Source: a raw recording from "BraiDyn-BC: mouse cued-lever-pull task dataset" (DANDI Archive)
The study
25 water-restricted, head-fixed mice trained for 15 sessions to pull a lever with the right forelimb within 1 s of a tone and hold it for a water drop. The collection was made to relate cortex-wide activity to movement and to behavioural change during learning.

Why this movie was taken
It is one of many routine recordings, not chosen for its content: awake female VG1-GC#73 (VGluT1-Cre::Ai162, 131 days), day 13, 56 of 107 trials rewarded. GCaMP6s in excitatory neurons reports population calcium, imaged through intact skull. Left panel: blue-excited fluorescence, fixed contrast. Right panel: blue minus violet dF/F against each pixel's 25th percentile in this clip, -5.2% (black) to +28.7% (white); some blood-flow signal remains on vessels. Olfactory bulbs top, visual cortex bottom, left hemisphere left. 199 frames, 0-59.4 s, each averaging 9 raw frames (about 0.3 s), so faster changes are blurred. Spatial scale not recorded. Tones (0.2 s): 3.8, 22.1, 33.4 s (pull too short, no water); 9.2, 39.2, 56.9 s (successful pull). Water: 9.9, 39.8, 57.3 s. Longer pulls: 4.2-5.2, 9.7-15.6, 22.4-23.8, 39.7-43.0, 46.8-48.2, 52.3-53.3, 57.2-59.4 s, with licking during parts of each; brief pulls also occur between tones.

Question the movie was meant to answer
Does cortical activity change around tones, pulls, licking and water, and if so where, when, and alike in both hemispheres?

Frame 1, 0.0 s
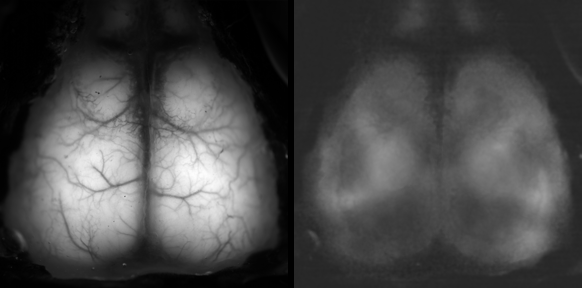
We are looking down on the dorsal cortex of an awake mouse, from the olfactory bulbs through the frontal motor areas and the somatosensory cortex to retrosplenial and visual cortex. VGluT1-Cre restricts GCaMP6s to excitatory neurons, so each pixel pools calcium from many cell bodies, dendrites and axons, weighted toward the upper layers. Spiking and synaptic input raise this calcium within a fraction of a second, and the indicator takes a second or more to decay. In a trained mouse, a tone should reach motor circuits that drive the right forelimb, mainly from the left hemisphere, while touch, limb feedback, licking and arousal engage wider, often bilateral networks. The experiment asks how these contributions unfold around each trial.

Before the first tone, the cortex is already active and regionally patterned. Excitatory populations in paired central patches, probably limb and trunk somatosensory cortex, sit clearly above their low-activity baseline, as does a posterolateral strip on each side. Frontal cortex is intermediate, and medial visual cortex is quieter. The two hemispheres match broadly, but the right posterolateral cortex is more active. This may be ongoing spontaneous activity, or calcium left over from movement just before the clip; one frame cannot separate them.

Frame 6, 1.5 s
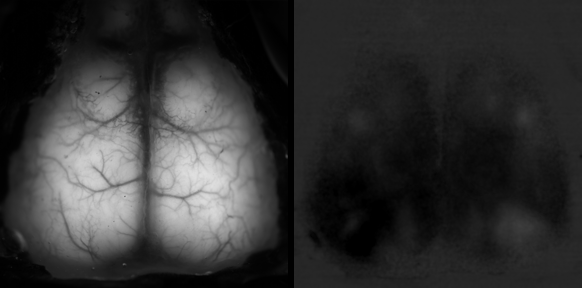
Excitatory populations across both hemispheres fall quiet before any tone, ending mostly below their 25th-percentile baseline. The decline is staggered. Frontal, midline and medial visual cortex fade first, while the paired limb/trunk somatosensory patches and posterolateral strips hold through about 0.6 s, then collapse by 1.2 s. That plateau argues against calcium simply left over from earlier movement, which should decay from the start; drive to somatosensory cortex probably continued and then stopped.

Against this decline, a compact lateral visual area on the right becomes most active at about 1.2 s, with a much smaller focus on the left, and is already fading at 1.5 s. With no tone, this is probably a spontaneous, unequal bilateral event, although an unrecorded visual input is possible. Small paired anterolateral foci also outlast their surroundings, perhaps in orofacial or forelimb cortex.

The broad dip probably reflects a shared lull in cortical firing, though imperfect blood-flow correction could deepen it.

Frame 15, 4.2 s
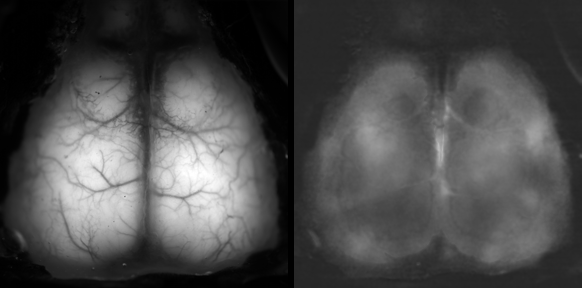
Around the first tone (3.8 s) and pull onset (4.2 s), cortical activity switches from a visual-dominated pattern to broad bilateral engagement. Before the tone, excitatory populations in lateral visual cortex stay active from about 2 s, roughly twice as strongly on the right, and only partly subside by 3.9 s. Frontal and somatosensory cortex briefly rise at 2.4 s, then fall again, consistent with spontaneous network fluctuation.

A right anterolateral focus is already active at 3.6 s, so it cannot be tone-evoked; orofacial or other movement is possible. Limb cortex barely changes in the 0.3 s after the tone begins, then jumps to about 10% in both hemispheres at 4.2 s, with a left lead in probable forelimb sensorimotor cortex, opposite the pulling limb. The rise therefore tracks the pull more closely than the sound, although preparation, limb feedback, arousal and a slower cue response still overlap. Paired frontal patches lag their surroundings. The sagittal sinus brightens evenly along its width, which fits blood better than brain motion: in other mice, midline draining and dural veins lose blood as movement starts [PMC11931294].

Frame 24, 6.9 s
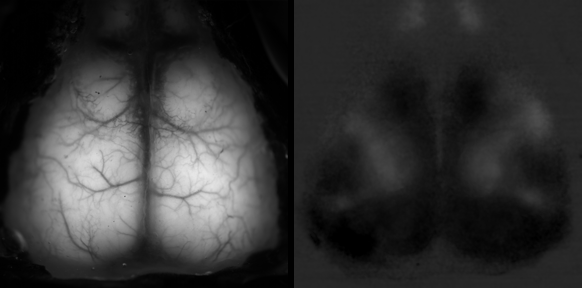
During the unrewarded pull (4.2-5.2 s), excitatory activity grows into a bilateral sensorimotor response and then collapses. It begins with a small lead in the left forelimb focus, opposite the pulling limb, but by 4.5-4.8 s both hemispheres have equally strong patches extending back toward hindlimb and trunk cortex. This rapid matching suggests that bracing, posture and whole-body feedback join the forelimb signal. Lateral foci, stronger on the right, probably add orofacial or secondary somatosensory activity, since the mouse licks from 4.5 s although no water comes. The medial frontal patches stay comparatively low.

After release, visual and medial frontal cortex fall first, and both lie clearly below baseline by 6.9 s. Limb cortex declines more slowly and is only faintly elevated then, consistent with waning input plus GCaMP6s decay. The midline signal peaks at 4.8 s and is already falling before release, which fits venous blood expelled at movement onset. The left olfactory bulb rises from 4.2-4.5 s and the right follows; both decline more slowly than cortex, perhaps through mitral and tufted cells active during sniffing.

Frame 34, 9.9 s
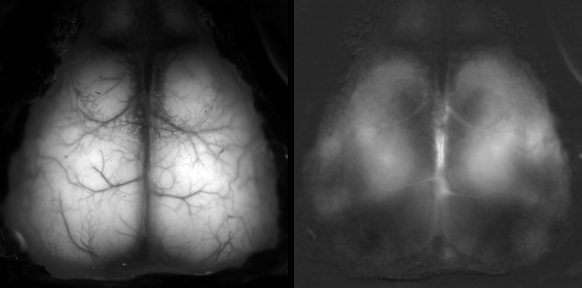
Excitatory cortex passes through a distinct internal state before the second tone, then returns to the sensorimotor pattern of the first pull. After a quiet spell, lateral cortex that fits whisker cortex and a medial frontal patch, probably secondary motor cortex, switch on first on the right (7.8-8.1 s). By 8.4 s both pairs are active, with midline cingulate/retrosplenial cortex, while limb cortex stays low. In other work, left or right whisker input drives whisker sensory and motor areas of one hemisphere together [PMC8285666], so this right-led start could follow left-whisker contact or whisking; a spontaneous event is also possible, as no tone has sounded. By 9.0 s it has mostly dispersed, leaving retrosplenial cortex and a right lateral visual focus.

Around the tone (9.2 s), right sensorimotor cortex leads. It was already rising at 9.0 s and barely grows in the sample after the tone, then climbs on both sides as the pull starts, so a strictly contralateral forelimb command does not explain the onset. By 9.9 s limb and lateral cortex are strong bilaterally, while the medial frontal patches are again relatively low. Water has only just arrived, so reward need not explain this rise. The bright sinus again fits movement-linked loss of venous blood.

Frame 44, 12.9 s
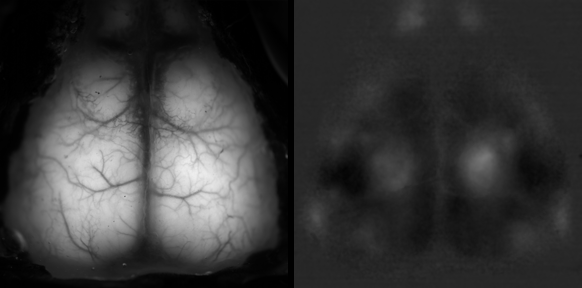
The cortical response peaks just after water and then fades while the mouse still holds the lever, so a held pull alone does not sustain broad excitatory activity. At 10.5 s frontal and sensorimotor populations are strongly active, and a compact left lateral focus joins, brighter than its right counterpart. It lasts while the mouse licks (10.0-11.7 s) and is nearly gone by 12.6 s with the lever still held, which fits orofacial or secondary somatosensory cortex engaged by licking. Body movement also drops from twice its session average to a third of it from about 12 s, so bracing or touch could contribute.

Frontal activity wanes by 11.4 s, while the paired limb patches contract to compact cores, probably hindlimb or trunk with a weaker forelimb extension. They fade as the body becomes still, which suggests that they follow body movement rather than lever position. The right core outlasts the left to 12.9 s, on the same side as the pulling limb, perhaps through uneven bracing.

Visual cortex falls below baseline at 12.0-12.3 s and then partly recovers as probable whisker cortex sinks lowest, so suppression shifts between areas. The olfactory bulbs again lag and outlast most of the cortex, perhaps with sniffing.

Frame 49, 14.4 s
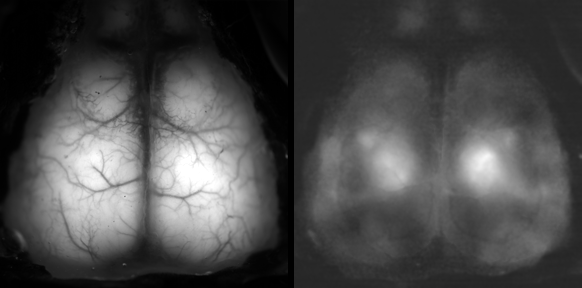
Excitatory limb cortex fires up again during the same held pull, without a new tone or water, as licking resumes at 13.8 s and body movement climbs to about twice its session average. Neither cue nor reward delivery is needed for this response; renewed movement and its feedback are the likeliest drive. The limb patches first fade to weak cores by 13.2 s, while paired far posterolateral foci, perhaps auditory or temporal association cortex, stand out. By 13.5 s medial frontal cortex rises slightly on both sides, probably secondary motor cortex, with a right lateral visual focus. Anterolateral cortex instead dips below baseline, more deeply on the right, during the pause in licking, perhaps because orofacial drive has lapsed.

Lateral somatosensory cortex joins by 13.8 s, then the limb patches surge through 14.4 s, with smaller anterolateral extensions that fit forelimb cortex. The right core becomes stronger, again on the pulling side. The small frontal lead could reflect preparation for a posture or grip adjustment, followed by body feedback. Medial visual cortex rises less, and the bulbs, lowest at 13.5-13.8 s, begin to rise again.

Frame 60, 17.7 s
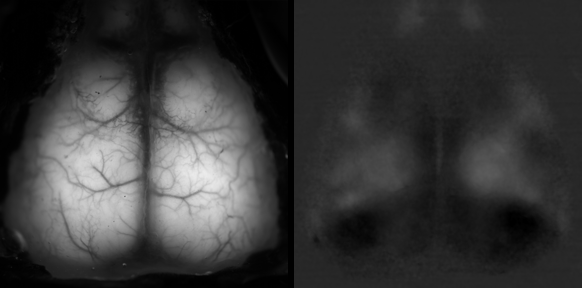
The renewed limb response recruits most of the excitatory cortex before the lever is released, outlasts the release by about 1.5 s, then collapses. By 15.0 s frontal, lateral and posterior visual populations have joined the limb patches. At release (15.6 s) paired far-posterolateral foci stand out, while the midline sinus brightens modestly, as it has with earlier movement.

The outlasting activity fits the mouse's behaviour: body movement stays at about twice its session average after release, and the mouse makes a brief pull at 16.9 s, so limb drive and feedback probably continue. Frontal cortex fades first, by 16.2-16.5 s, whereas limb cortex stays strong on both sides, its right-sided lead shrinking. By 17.1 s activity shifts into anterolateral bands, stronger on the right, and posterolateral strips, as visual cortex falls; the mouse may be repositioning its limbs or moving its face.

Between 17.1 and 17.7 s activity drops almost everywhere, leaving weak limb patches, which fall from about 19% to 5%. Lateral visual cortex sinks lowest on both sides. So abrupt a fall suggests a shared loss of drive, probably deepened by residual blood-flow signal, rather than GCaMP6s decay alone.

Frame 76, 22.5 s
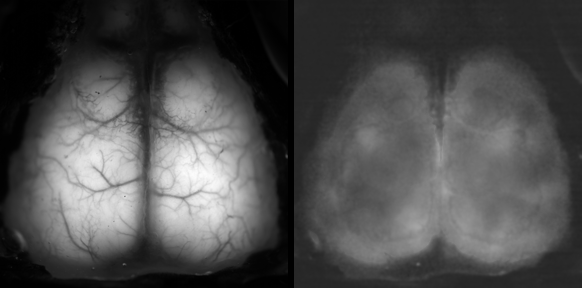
Excitatory cortex cycles through several states before the third tone, then activates almost everywhere. Limb cortex re-engages on both sides by 18.6 s, extending toward the forelimb area, just after a brief uncued pull (18.2-18.5 s) accompanied by licking, so even a short action drives it. The response peaks at 18.9 s at about 13%, roughly half that of the longer pulls, and has largely dispersed by 19.5-20.1 s.

Posterolateral foci, perhaps posterior whisker or parietal cortex, strengthen from 20.4 s, and by 21.0 s paired medial frontal foci stand out with them against quiet limb cortex. This resembles the 8.4 s state, but with lateral foci lying further back, so it may be a related rather than identical network. At 21.6 s limb cortex sinks far below baseline while visual and midline cortex rise, so the lull is selective; body movement is low, which fits stillness.

Medial visual and retrosplenial cortex are already strong at 21.9 s, before the tone (22.1 s), and peak at 22.2 s, so their elevation at 22.5 s is carryover. After pull onset (22.4 s) both hemispheres rise together, with paired probable forelimb foci. The breadth suggests arousal plus movement, with slight brain displacement around 21.9-22.2 s.

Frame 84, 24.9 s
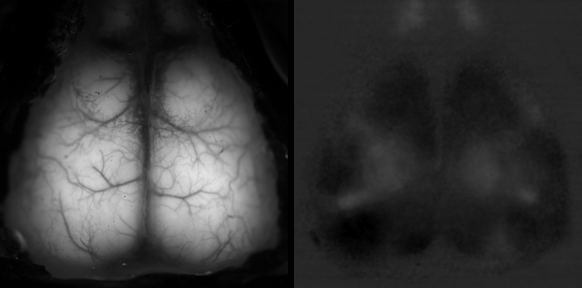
The third cued pull, also unrewarded, drives a sequence through excitatory cortex much like the first. Paired forelimb foci lead, broad limb activation joins by 22.8 s, and activity then concentrates in probable hindlimb/trunk patches, strongest around 24.0 s, just after release. These patches are nearly matched across hemispheres, so one-limb control is a poor explanation; bracing and whole-body feedback fit better. The midline sinus again brightens early in the pull and fades before release, as expected if movement expels venous blood.

Lateral foci stand out by 23.4 s, compact on the left and broader on the right, and fade soon after licking ends: the mouse licks from 22.9 to 23.5 s although no water comes. Water is therefore not needed, and dry licking remains a good candidate for the focus seen at 10.5 s. As they fade by 24.0 s, posterolateral strips bordering visual cortex strengthen; these may be posterior whisker or parietal cortex.

Between 24.0 and 24.6 s most cortex collapses. Frontal and much of visual cortex drop below baseline, while limb patches and strips persist weakly at 24.9 s. The bulbs rise by 23.4 s and again outlast most cortex.

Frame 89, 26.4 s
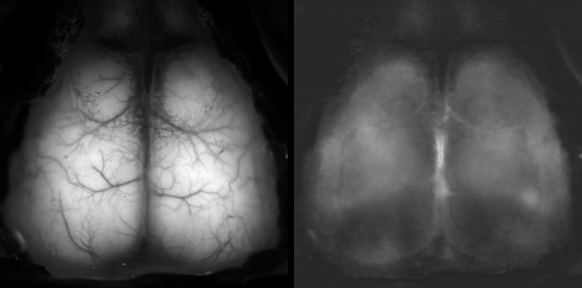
Excitatory cortex sinks into another lull, then rebounds across both hemispheres as the mouse makes a brief uncued pull (26.1-26.4 s) and licks. As limb activity fades, weak medial frontal foci appear at 25.2 s, stronger on the right. By 25.5 s frontal and lateral somatosensory cortex lie far below baseline on both sides while midline and medial visual cortex stay near it, so the suppression is again selective.

The left hemisphere recovers first. At 25.8 s right anterolateral cortex is still deeply suppressed, although a right lateral visual focus rises. By 26.1 s a left focus, probably forelimb cortex, reaches about 10% against 3% on the right, and by 26.4 s limb and lateral cortex are active bilaterally, with medial frontal patches and most visual cortex lower. The left recovery begins just before the lever registers and leads as it moves, fitting command and feedback for the right forelimb, followed by whole-body feedback. The even brightening of the sinus fits blood leaving it with movement, and residual blood-flow signal may inflate the rise.

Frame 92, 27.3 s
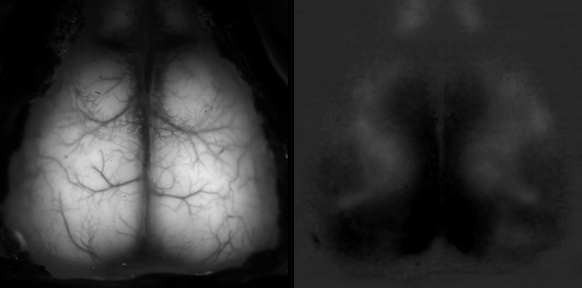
The activation around the brief uncued pull ends in the same order as the responses around longer pulls: excitatory activity narrows to limb cortex and then fades. By 26.7 s, with the lever released, paired probable hindlimb/trunk patches stand out, slightly stronger on the left, with a compact right posterolateral focus, as medial frontal cortex falls. A pull of about 0.3 s thus engages the same sequence without tone or water, but limb cortex falls from its peak of about 14% to near baseline within 0.6 s.

The midline sinus signal vanishes within about 0.3 s of release while limb activity persists, so it does not explain the lasting limb signal. Its even filling argues against sideways brain movement; rapid refilling of the vein as movement stops is likelier, though the violet correction may be incomplete there.

Right lateral visual cortex strengthens through 26.7-27.0 s without a left match, then fades. By 27.3 s retrosplenial, medial frontal and medial visual cortex lie deepest below baseline. At 25.5 s lateral cortex was lowest, so lulls differ in where they silence cortex. The bulbs rise by 26.7 s and again outlast most of the cortex.

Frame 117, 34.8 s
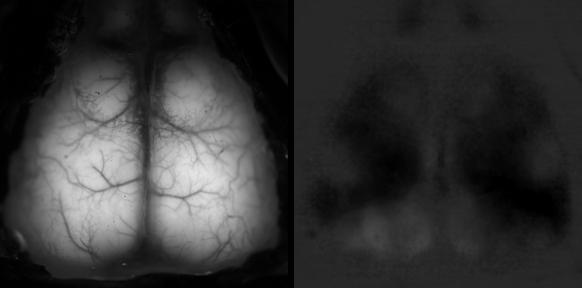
Excitatory cortex drifts through weak internal states before the third failed trial (tone at 33.4 s), whose too-short pull is followed by only a slight limb response. At 28.5 s medial frontal patches, faint lateral foci that fit whisker cortex and a right lateral visual focus are weakly active while limb cortex lies below baseline, resembling 8.4 s. Brief pulls at 29.0 and 29.8 s are each followed within about 0.3 s by a small bilateral limb rise, about 7% and 4%, against about 20% in the longer pulls.

Lateral visual cortex stirs at 31.5 s and peaks at 32.1 s in both hemispheres, beyond 28% on the right and about 19% on the left, with right anterolateral cortex raised too. This event precedes the tone and comes with little body movement, so spontaneous activity or unrecorded visual input is likely; the brain shifts slightly then, too little to explain so strong a focal signal.

Lateral and frontal foci are up by 33.0 s, so they are not tone-evoked. Limb cortex stays below baseline at 33.6 s, rises about 6 points on both sides at 33.9 s, just after the brief pull (33.8 s), and is suppressed again by 34.5 s. Short actions thus touch the same limb areas only briefly, although a slower cue response could contribute.

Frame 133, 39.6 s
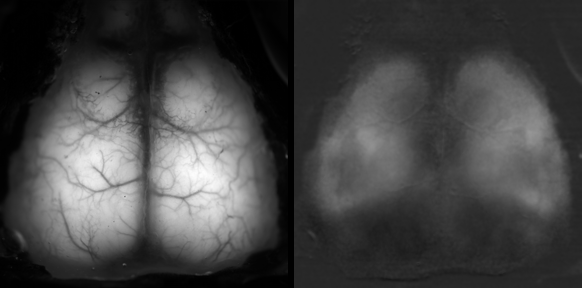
Excitatory cortex moves through several internal states before the fourth tone (39.2 s), then switches to the broad sensorimotor pattern. Midline and medial visual cortex rise at 35.1-35.4 s; a brief pull at 35.4 s is then followed at 35.7 s by a small limb rise, about 7% on both sides with a compact right focus, as after the other short pulls. By 36.3 s activity has retreated to lateral visual cortex, on both sides.

At 37.2 s the medial frontal-whisker state returns strongly with retrosplenial cortex, while limb cortex sinks below baseline. At 38.4-38.7 s its frontal and lateral foci are active almost only on the right, as at the right-led start near 8.1 s. That these areas can engage within one hemisphere fits known same-side links from whisker sensory to whisker motor cortex [PMC8285666], perhaps driven by left-whisker input, and argues against global arousal alone.

Limb cortex has begun to rise by 39.0 s and does not grow in the sample just after the tone. By 39.6 s, around pull onset (39.7 s), frontal, limb and lateral cortex are active bilaterally, with a left probable forelimb focus, while visual cortex stays low. Water arrives at about 39.8 s, so reward did not start this rise; preparation, early movement and a slower cue response remain inseparable. The brain shifts slightly here.

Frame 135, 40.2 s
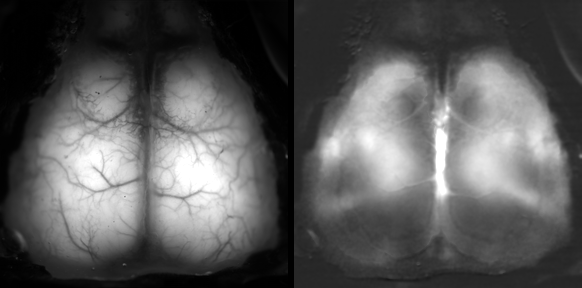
The rewarded pull (from 39.7 s) drives excitatory sensorimotor cortex from a moderate rise to a strong bilateral response. Most of the jump occurs by 39.9 s, with a smaller gain by 40.2 s. The left focus that fits forelimb cortex, opposite the pulling limb, leads and stays most intense, while probable hindlimb/trunk patches build behind it on both sides. This repeats the first pull's sequence, as expected if forelimb control and feedback are joined by bracing.

Lateral foci sharpen on both sides, compact on the left and broader on the right. They fit orofacial or secondary somatosensory cortex, and licking starts with the pull at 39.7 s, before water at 39.8 s, so anticipatory licking, drinking and the pull itself cannot be separated here. The cores of the medial frontal patches stay relatively low, so the pull state again differs from the frontal-whisker state at 37.2 s. Visual cortex rises only modestly, which argues against uniform arousal. The sinus brightens abruptly and evenly across its width; the brain shifts only along the sinus, which cannot produce this, so movement-linked loss of venous blood is likelier.

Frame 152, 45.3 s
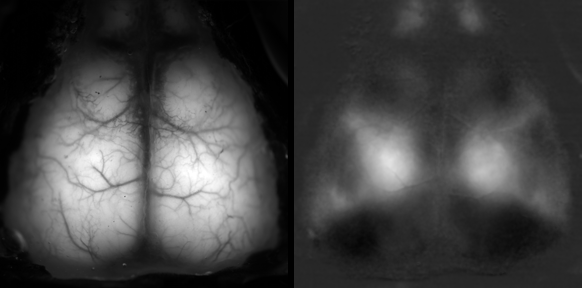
Excitatory limb cortex stays active through the rewarded hold and more than 2 s past release (43.0 s), while the rest of the cortex withdraws. Body movement stays at two or more times its session average throughout, including after release, so continuing movement and its feedback probably sustain the signal, rather than GCaMP6s decay alone. By 41.1 s frontal activity has waned and a compact right core, probably hindlimb/trunk, is the brightest spot, on the pulling side, while the left forelimb extension remains stronger than the right. Two opposite biases thus coexist: contralateral forelimb and ipsilateral trunk or hindlimb, the latter also seen after the first rewarded pull and compatible with uneven bracing. By 44.4-45.3 s the left is stronger overall, as activity extends anterolaterally toward forelimb cortex.

The compact left lateral focus lasts through the licking, which ends at 42.9 s, and is nearly gone by 43.8 s, compatible with orofacial drive, though the hold ends then too. Between 44.4 and 45.3 s lateral visual cortex drops below baseline on both sides, and parts of frontal cortex dip. The bulbs again rise late, perhaps with sniffing.

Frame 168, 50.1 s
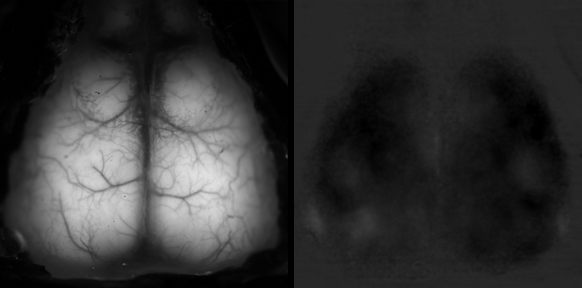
Excitatory cortex repeats the pull response when the mouse pulls without a tone or water (46.8-48.2 s), strong evidence that the action, the licking that goes with it and their feedback are enough to drive it. Limb activity left from the rewarded trial first collapses by 46.2 s, with visual cortex lowest, especially on the right. In the sample at pull onset, limb and midline cortex are rising, while right anterolateral cortex is still suppressed.

By 47.7 s the limb patches are strong on both sides, the left core slightly stronger, with extensions that fit forelimb cortex, broader on the right, so contralateral control alone again falls short. Lateral foci also appear on both sides, clearer on the left, during recorded licking (47.2-48.0 s), so they do not need water. The bright sinus again fits movement-linked loss of venous blood.

After release, limb activity fades through 49.2 s, outlasting the medial frontal cores, which are low by 48.6 s. Lateral foci that fit whisker cortex remain faintly at 49.5-49.8 s. By 50.1 s nearly all cortex is below baseline, deepest frontally and laterally, except a weak left lateral visual focus. The bulbs have faded too.

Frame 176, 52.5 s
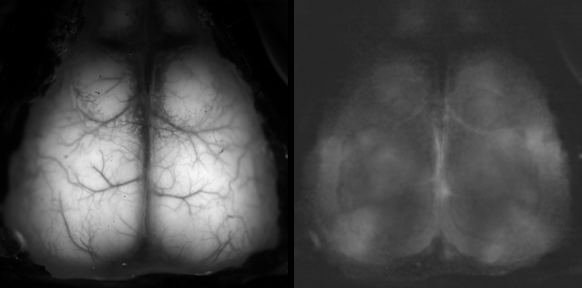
Excitatory cortex leaves its lull in stages, from the midline outward, before the mouse makes another uncued pull (from 52.3 s). By 50.4 s retrosplenial, cingulate and medial visual cortex rise on both sides while lateral frontal and somatosensory cortex stay suppressed. A brief pull at 50.8 s then coincides with a small bilateral limb response: by 51.0 s paired limb patches with forelimb extensions reach about 6% and visual cortex is low.

As limb activity fades, lateral visual cortex switches on in both hemispheres by 51.3 s, while probable whisker cortex dips, more on the right. Visual activity is weaker but still present at 52.2 s, so its presence at 52.5 s is partly carryover, not a pull response.

Just after pull onset, as licking starts, both hemispheres rise together, strongest in right anterolateral cortex, perhaps orofacial, with limb patches still modest. Again the pulling limb's opposite hemisphere does not dominate. The bright sinus and vessels point to movement-linked blood changes, which may inflate this rise.

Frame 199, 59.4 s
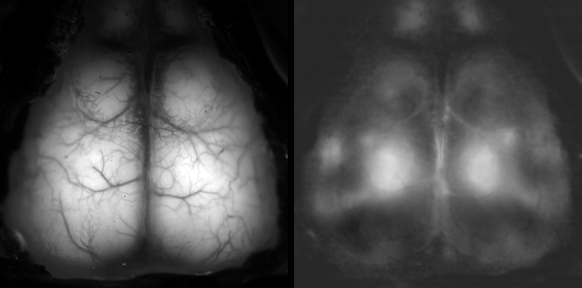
Excitatory limb cortex responds to the uncued pull and then again to the final rewarded one, with a selective silence between. By 53.7 s, just after release, limb patches with forelimb extensions and posterolateral strips are strong on both sides, more so on the left. By 54.9 s they have collapsed, leaving lateral visual foci. At 55.8 s paired medial frontal and probable whisker areas sink lowest together, the inverse of the frontal-whisker state, which suggests shared drive to both.

Anterolateral bands, stronger on the right, and weak left foci are already present before the tone (56.9 s) and do not grow in the sample beginning at 57.0 s. Limb cortex jumps at 57.3 s, just after pull onset (57.2 s), and by 58.2 s the sensorimotor response is broad and bilateral, so it follows action more closely than sound. The sinus flares with the pull, as before, probably through venous blood loss.

By 59.4 s, still holding and licking, with body movement at its highest, frontal activity wanes, visual cortex is low, limb cores persist and the bulbs rise. The compact left lateral focus returns. It also appeared during dry licking at 53.1-53.4 s, so it fits licking rather than water. The left limb core is slightly stronger here, so the earlier rightward shift is not a fixed feature of reward.

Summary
Excitatory populations across this cortex switch between whole-network states, and movement with its body feedback appears to drive the strongest one. Across successive 2 s periods, limb-cortex activity follows the body-movement sensor closely (correlation 0.92). During longer pulls, frontal, forelimb and lateral areas activate in both hemispheres, then activity narrows to paired limb cores, probably hindlimb/trunk, while frontal and visual cortex withdraw. This happens in unrewarded (4.2-5.4, 22.5-24.0 s), rewarded (9.9-11.4, 39.6-42.6, 58.2-59.4 s) and uncued pulls (47.7, 53.7 s). Most brief pulls bring smaller versions of about 4-14% (18.6, 26.4, 29.1, 30.0, 33.9, 35.7, 51.0 s). Limb cortex fades when the mouse holds the lever but is still (12.9 s), resurges as movement and licking resume (14.4 s), and outlasts release while movement continues (16-17, 44-45 s).

Between these episodes came selective lulls (25.5, 50.1, 55.8 s), a medial frontal-whisker state with quiet limb cortex (8.4, 37.2 s, weaker at 28.5 s) and lateral visual activity (2.1-3.6, 32.1, 36.3, 51.3 s), the last with little body movement. Internal dynamics, arousal and unscored movement probably contribute.

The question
Partly answered. Activity clearly changes around pulls, short or long, on both sides. The hemispheres are broadly alike, with changing biases: left forelimb early (4.2, 26.1, 40.2 s), right at another onset (9.6 s), right limb core later (12.9, 42.0 s), left slightly ahead at 59.4 s.

The tone alone had no evident immediate effect: in the five trials with a clean sample between tone and pull, limb cortex did not rise (3.9, 9.3, 33.6, 39.3, 57.0 s). A slower cue response is not excluded: in an earlier session of this mouse (day 10), several tones without a recorded pull were followed within about 0.7 s by modest bilateral limb activity. Uncued pulls show that neither tone nor water is required, and no separate water effect can be isolated because licking accompanies every longer pull. The 0.3 s averaging, few trials, ongoing activity and vessel signal limit timing and cause.

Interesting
1. Medial frontal and probable whisker cortex rise together while limb cortex is quiet (8.4, 37.2 s), start on the right at 8.1 s, stay almost wholly right at 38.7 s, and fall together at 55.8 s. A one-sided whisker circuit or an intrinsic network could do this; whisker input is known to excite whisker sensory and motor areas together [PMC8285666]. Recurrence is fairly certain, cause unknown. Test with whisker video, whisker trimming and frontal silencing.

2. A compact left lateral focus, weaker on the right, follows licking rather than water: it appears during dry licking (23.4, 48.0, 53.4 s), fades when licking stops in a continuing hold (12.6 s) and returns with it (14.1 s). Body movement changed then too, so confidence is moderate. Test with free water without pulling, spout repositioning and orofacial mapping.

3. The olfactory bulbs follow limb cortex by about 0.3-0.6 s and outlast most cortex (12.9, 24.9 s), while the sagittal sinus flares early in pulls (4.8, 40.2 s). Sniffing could drive the bulbs, but slow blood flow could too. The sinus flare fits veins losing blood as movement starts, known from running mice [PMC11931294], better than brain displacement. Test with respiration recording, naris block and a calcium-insensitive fluorophore.

